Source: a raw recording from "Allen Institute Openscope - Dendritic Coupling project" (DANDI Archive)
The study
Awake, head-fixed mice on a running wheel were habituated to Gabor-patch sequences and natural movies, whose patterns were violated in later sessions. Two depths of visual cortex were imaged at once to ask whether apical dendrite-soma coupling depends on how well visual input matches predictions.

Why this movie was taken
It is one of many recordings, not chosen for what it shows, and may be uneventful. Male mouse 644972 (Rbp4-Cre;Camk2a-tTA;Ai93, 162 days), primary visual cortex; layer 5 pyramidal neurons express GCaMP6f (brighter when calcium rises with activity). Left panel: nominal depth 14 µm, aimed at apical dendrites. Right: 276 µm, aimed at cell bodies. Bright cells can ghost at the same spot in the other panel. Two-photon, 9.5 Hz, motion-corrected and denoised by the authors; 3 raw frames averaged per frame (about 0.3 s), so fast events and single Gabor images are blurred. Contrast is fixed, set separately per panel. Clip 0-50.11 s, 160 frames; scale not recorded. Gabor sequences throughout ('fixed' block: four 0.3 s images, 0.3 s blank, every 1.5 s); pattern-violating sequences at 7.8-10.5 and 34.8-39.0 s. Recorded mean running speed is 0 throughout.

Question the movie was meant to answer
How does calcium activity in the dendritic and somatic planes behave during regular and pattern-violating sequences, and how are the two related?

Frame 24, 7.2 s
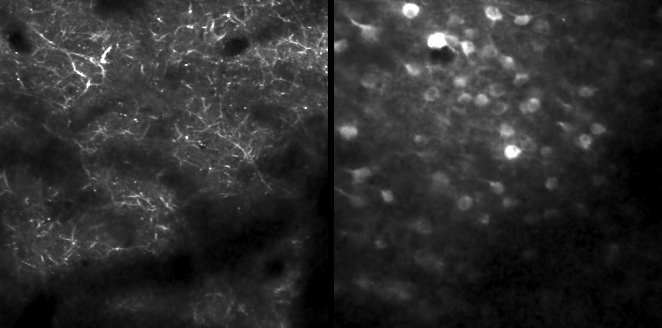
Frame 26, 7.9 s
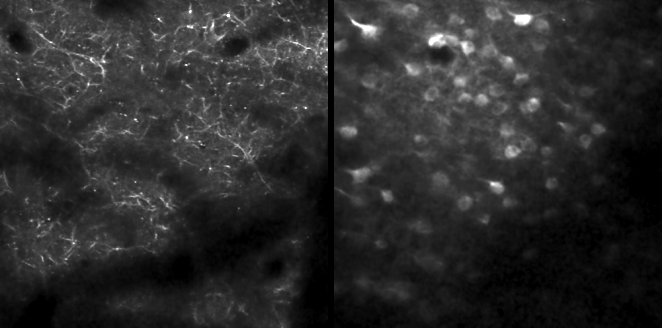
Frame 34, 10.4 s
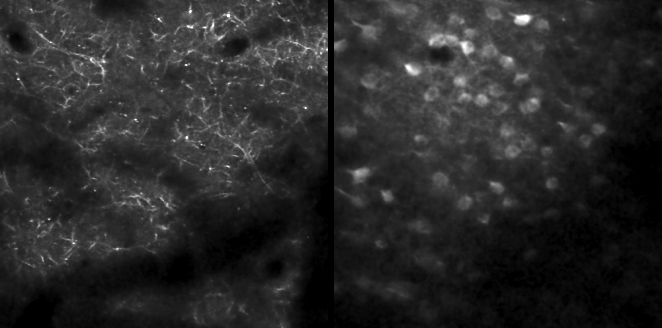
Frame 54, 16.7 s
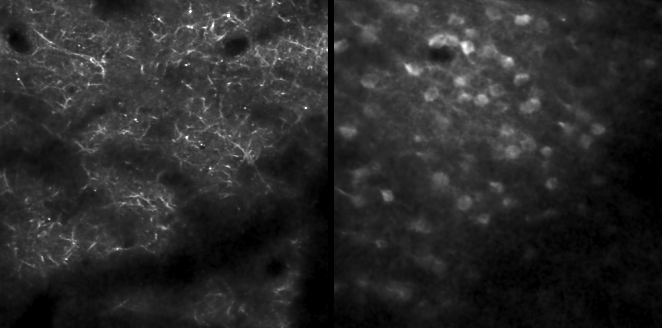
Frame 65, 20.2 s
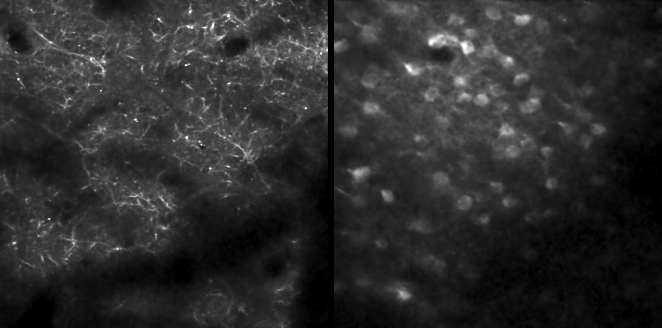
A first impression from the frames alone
The same tuft branches seem to relight at near-whole multiples of the 1.5 s Gabor cycle. Seen: branch groups that lit more than once did so at 6.9 and 47.6 s (forked end), 7.2 and 37.2 s (branches beside it), 23.3 and 42.9 s (upper-margin segments), and 35.3 and 48.8 s (junction spot and nearby pair). From frame times, the gaps are about 27.1, 20.0, 13.0 and 9.0 cycles, each within about half a frame of a whole number. The thick junction dendrite also reactivated about one cycle after 23.3 s. Inference: each dendrite may prefer one image or position in the sequence and respond on rare trials, which would hide stimulus locking in such sparse activity. Caution: this was found post hoc in few events, frames are 0.3 s, and somata are mixed (the low soma at 17.3, 20.2 and 28.7 s does not fit). Pooled over all clear tuft events, the phase preference is only suggestive, so any locking would be branch-specific.

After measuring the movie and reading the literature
Some tuft branches relight in step with pictures
When a patch of a mouse visual-cortex dendrite lights up more than once, the gap is a near-whole number of 1.5-second picture cycles about twice as often as chance predicts (50 of 105 repeats in five recordings), although just over half of repeats miss.

The tests that would settle this cannot be run here: full-session phase per dendrite, identity of each image, shuffled image order and branches traced to cells. What follows concerns timing only.

Layer 5 pyramidal cells in this mouse fire rarely, and their tuft branches flash briefly. The first reader saw branches flash twice a whole number of 1.5 s picture cycles apart. The flashes are real, and 3 of the 4 named pairs stand: the fork, the upper-margin segments and the junction spots. The fourth joins two different branches. The reader also passed over repeats that miss, at 15.28, 23.67, 6.31 and 10.64 cycles.

I detected every tuft event automatically and measured every repeat of the same footprint. In this clip 4 of 9 pairs lie within a tenth of a cycle; mean cosine is 0.58 (p 0.006-0.01), while false periods of 1.3 and 1.7 s give nothing. Without the reader's pairs the clip is inconclusive (7 pairs, p 0.059). At the strictest overlap the best period is 1.76 s (6 pairs).

Other recordings support it unevenly. The same mouse a day earlier gives 11 of 13 (p 0.0005). Another mouse gives 31 of 65 (p 0.0005), nearly all from its first 20 s, when it mostly ran; 3 of 6 later (p 0.04). A third gives 4 of 16 (p 0.09-0.10), and one session gives 0 of 2. Together 50 of 105 tuft repeats fit, about twice chance, and 55 miss. Without the reader's pairs the pooled effect remains (96 pairs, p 0.0002). Cell bodies show it, 160 of 399. One natural-movie recording, from another mouse that ran for part of it, shows chance levels in both planes.

Processing is unlikely to have produced it: random times through the same three-frame averaging show no bias to 1.5 s. Frame-wide brightness ripples at 1.5 s by about 1-2%, far below the flashes.

The likeliest reason, inferred and not tested, is ordinary vision. In the sister study each image keeps its patch locations while orientations are redrawn, so cells suited to different images should fire at different phases on some trials. Learned timing or a response to image onset would look the same. Since layer 5 tuft transients are usually tuft-wide (PMC6974354) and somata lock too, the preference more likely belongs to cells than to branches.

The record has no paper. The nearest, PMC10860604, reports sequence-aligned responses and time-resolved decoding in the same compartments. What is left as new is small: individual footprints' rare flashes tend to recur at the same phase of the cycle.

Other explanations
1. Chance plus post hoc choice. The reader's four pairs were selected and one is mis-matched. As an account of this clip alone it stays possible (10-20%: p 0.059 without the reader's pairs). It does not explain 430 or 856.

2. Population-wide pacing with no footprint-specific phase. Expected mean cos under permuted identity is 0.03-0.05 against 0.58 (main) and 0.52 (856), so not the whole account in those; frame-wide brightness does carry a 1.5 s component. Under 10%.

3. Learned rhythm or prediction at a sequence position, or a response to the blank-to-image onset, instead of image preference. Cannot be separated here. About 20%.

4. Monitor light leak. The 1.5 s ripple is about 1-2% of brightness in tissue and grows with brightness; in the darkest 5% of pixels it is relatively larger (3-35% of a near-zero level), so a small additive leak is not excluded. It cannot make 70-300% local transients. Under 3%.

5. Frame averaging, denoising, excerpting. Random event times passed through the same 3-frame averaging and onset rule give mean cos -0.025 +/- 0.011, so no bias towards 1.5 s. Denoising has no known 1.5 s period and 721 had the same processing. Under 2%.

6. Locomotion or breathing. Wheel reads 0 in main, 430, 334 and 408; running could contribute in 856.

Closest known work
Nearest: PMC10860604 (opened, passages). L5 distal apical dendrites and somata in mouse V1, same Gabor sequence; sequence-aligned dF/F, U-vs-D selectivity, orientation decodable at different sequence timepoints. Same: stimulus-sequence signals in these dendrites. Left as new: only that individual footprints' rare large transients recur at preferred cycle phases.

PMC10192216 (opened, passages): sister dataset; patch locations fixed per image through a session, orientations resampled each repeat. Supplies the likely reason.

PMC10849505 (opened, passages): V1 L2/3 somata with ABCD gratings; element-selective cells, fewer after training. Differs: layer, somata.

PMC6974354 (opened, passages): V1 L5 tuft transients mostly tuft-wide, under 3% branch-specific, activity raised by visual stimulation. Suggests the preference belongs to cells.

PMC11677229 (listing only, not opened): selective L5 tufts in barrel cortex.

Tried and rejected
The 7.2/37.2 s pair as one branch: rejected by footprint overlap. Pooled event phase: weak in main tuft (R 0.24, p 0.11), absent in main soma (R 0.06, p 0.85). Main soma scan: 1.5 s is beaten by 1.76 s at IoU>0.15 and >0.25. Other finer-scan peaks off 1.5 s at IoU>0.4: 430 soma 1.74, 334 soma 1.36, 408 tuft 2.38. False 1.3 and 1.7 s periods: none of the ten Gabor plane-movies significant (smallest p 0.07). Coarser merging of co-active events and +/-3 s jitter leave results unchanged. Simulated power for 9 pairs: 51% if half are locked, 100% if all, so 334's 2 tuft pairs are uninformative. 334's 9.8 s blank is too short for a no-stimulus control. Not run: full session at raw 9.5 Hz, stimulus table by image, natural movies or grey screen in this same mouse; none is available here. Most p-values are uncorrected for the several settings and movies.

